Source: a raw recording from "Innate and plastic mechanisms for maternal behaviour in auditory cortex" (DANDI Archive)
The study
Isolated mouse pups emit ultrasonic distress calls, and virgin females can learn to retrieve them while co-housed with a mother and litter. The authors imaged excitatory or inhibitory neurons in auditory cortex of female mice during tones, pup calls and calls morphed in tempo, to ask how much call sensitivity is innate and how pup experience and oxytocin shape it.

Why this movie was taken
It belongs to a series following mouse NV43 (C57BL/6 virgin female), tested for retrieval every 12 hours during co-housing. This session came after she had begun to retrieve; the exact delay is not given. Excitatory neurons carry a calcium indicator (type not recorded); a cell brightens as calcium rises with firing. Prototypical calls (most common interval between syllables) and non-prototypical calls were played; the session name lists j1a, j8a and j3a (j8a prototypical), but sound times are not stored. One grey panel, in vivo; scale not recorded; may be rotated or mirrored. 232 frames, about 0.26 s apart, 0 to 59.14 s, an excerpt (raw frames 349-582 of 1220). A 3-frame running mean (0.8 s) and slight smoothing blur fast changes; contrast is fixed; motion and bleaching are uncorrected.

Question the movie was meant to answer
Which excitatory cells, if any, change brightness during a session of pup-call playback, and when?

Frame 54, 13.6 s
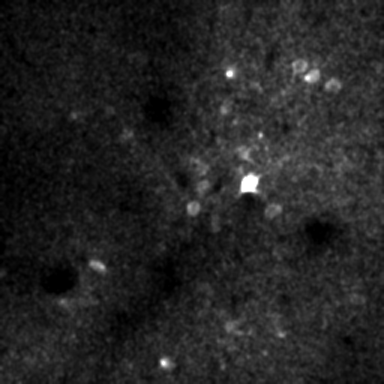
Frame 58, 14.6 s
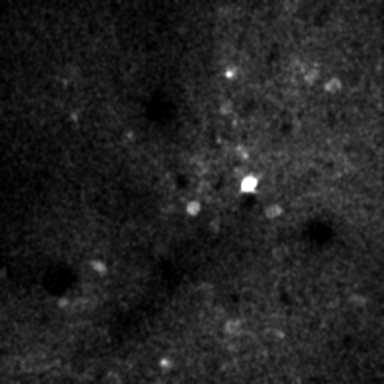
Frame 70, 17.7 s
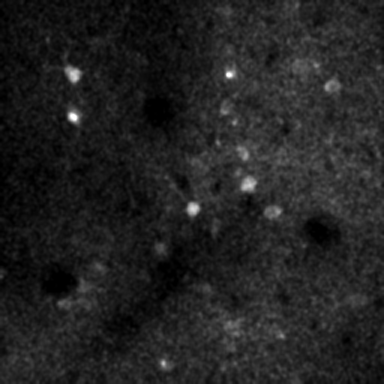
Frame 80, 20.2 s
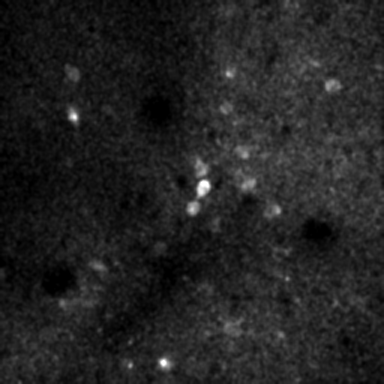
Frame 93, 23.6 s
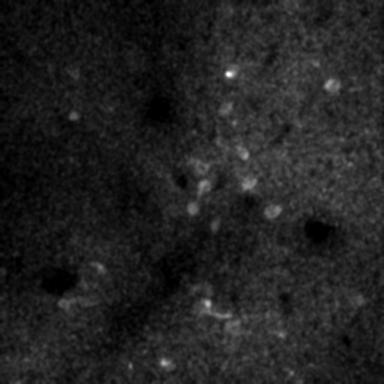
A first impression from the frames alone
The 13 s and 33.5 s coalition has a weaker possible third recurrence near 53.5 s, giving about 20 s spacing. Seen: the vessel-side neuron takes off near 13.1 and 33.5 s and rises moderately near 53.5 s, each time with the soma above the round one; faint outlines also appear in the upper region at 54.0-54.3 s. The gaps are about 20.4 and 20 s. Inference: one of three sounds played in rotation at about 6.7 s would recur every 20 s, and the session name lists three sounds, but playback order and interval are not known. A cell with a long refractory or recovery cycle is an alternative. The third event is weak and coincides with a small tissue jolt.

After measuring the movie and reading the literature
Neuron flares three times, about 20 seconds apart
In the auditory cortex of a mouse during pup-call playback, one nerve cell brightens at about 13, 33.5 and (weakly) 53.5 seconds, but three flashes cannot show a rhythm, and in another recording of the same field the cell flashes at uneven gaps.

The test that would decide this finding, aligning events to sounds or to the rest of the recording, cannot be run: playback times are not stored and only 232 of 1220 frames were decoded. The tests that could be run do not support a 20 s rhythm, and some are too weak to exclude it.

What is seen: a neuron beside a vessel, in the auditory cortex of a virgin female that had begun to retrieve pups, brightens in 3 of 3 stated windows, with onsets at 13.1, 33.5 and 53.0 s. The first two saturate the display; the third is about a third as tall and short. It coincides with a jolt and the deepest focus dip of a reference cell. Registration leaves it unchanged, it is centred on the cell, and at the one other equally deep dip the cell dimmed. I take it as probably real calcium, though axial motion is not excluded.

The coalition narrows. Of four named cells, four rise at 13 and 33.5 s, two at 53.5 s. The upper ring somas stay at ordinary levels. The partner soma joins all three times but has six other peaks, and chance agreement is 0.07. Another spot joins at 33 and 53 s only.

Does 20 s mean anything? Three events give two gaps, equal to within 0.9 s; random triples do as well in up to 7-10% of draws, before selecting the cell. Same-cell recurrence at this lag (p=0.034) rests on the selected cells and is 0.25 without them. With bursts kept intact, the movie has neither a 20 s (p=0.885) nor a 6.3-7 s rhythm (p=0.198). Against my reading, NV36 shows a nominal 20 s signal (p=0.032-0.038), another run of this mouse a nominal 6.4 s one (p=0.015, 0.155 over the scan), and my lag test missed injected rotations.

In that other run the cell fires at 1.5, 8.2, 37.9 and 52.2 s: none of three gaps is near 20 s. This excludes a fixed 20 s recovery cycle, not call rotation, because that run is listed with prototypical calls only.

Could processing make it? The 0.8 s running mean blurs onsets by about a frame and hides order among cells; the fixed contrast hides true peak size; the excerpt permits only three events 20 s apart. None creates the brightenings; the excerpt can create the look of a rhythm.

I infer chance spacing of sparse, irregular firing (65%) over call rotation (25%); cause is untested. The source paper could not be opened. The nearest opened paper, PMC12685297, already describes variable sparse ensembles on repeated sounds; nothing general is left as new.

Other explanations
(1) One of three calls in fixed rotation, about 6.7 s apart: about 25%. For: session name lists three calls; the soma above the round one peaks near 6.7, 13.1, 20.2, 26.6, 34, 46.3, 54 s (7 of its 9 peaks near such a grid, near-absent at 40 s); lag test in other multi-call movies p=0.088, 0.038, 0.61 v 0.36, 0.41 in the two single-category movies; NV36 20 s fold p=0.032 with bursts kept. Against: main movie 20 s fold p=0.75 and 0.885 with bursts kept; main 6.3-7.0 s fold p=0.198 with bursts kept (the nominal p=0.036 of a check does not survive); rec_15981048 p=0.015 in that band but 0.155 over the whole scan. Lag test recovered injected rotations in 0-1 of 8 runs, so it cannot exclude rotation.
(2) Fixed 20 s recovery cycle of the cell: below 3%; it refires after 6.7 and 14.3 s. A looser state-dependent cycle is untested.
(3) Other causes of spacing (infraslow state, behaviour): about 7%; no 20 s population-rate peak in main, behaviour not recorded.
For the third event alone: focus or tissue motion about 10%; real activity tied to an animal movement about 10%. Neither explains the first two, which have no jolt.

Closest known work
Nearest opened: PMC12685297 (passages), two-photon imaging of mouse auditory cortex. Same: states that repeats of one sound activate differing sparse ensembles, as strong-strong-weak events with changing partners would look. Differs: tones at known times, holographic stimulation, no pup calls. Left as new: nothing general, only this cell's times. PMC8376248 (passages opened): coactive ensembles recur in visual cortex, spontaneous and evoked, with members partly changing; differs in area and timescale of weeks. PMC8387235 (passages opened): same co-housing approach, photometry responses to six played-back calls; no single cells, no playback interval in the passages read. PMC2214813 and PMC4697675: abstracts only, not opened.

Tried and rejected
Independent-shift nulls (lag z=3.4 at 20.5 s in main; 6.4 s fold 0 of 500 in rec_15981048; 20 s fold 0 of 500 in NV36): ignore shared bursts, so replaced by joint-block and burst-keeping nulls. Global lag maxima not significant in any movie (p 0.31-0.87). Common stimulus clock in NV43: best periods 5.52 (at scan edge) and 6.40 s, not the same. Joint-block lag test: failed its positive control. Equal-gap count over all cells: missed the known case. Order of the two partners (soma first at 13 s, last at 53.5 s): offsets up to 0.5 s lie within the 0.8 s running mean, not interpreted. First registration script failed and was rewritten. First vessel-cell ROI in rec_15981048 was off-centre; recentred.

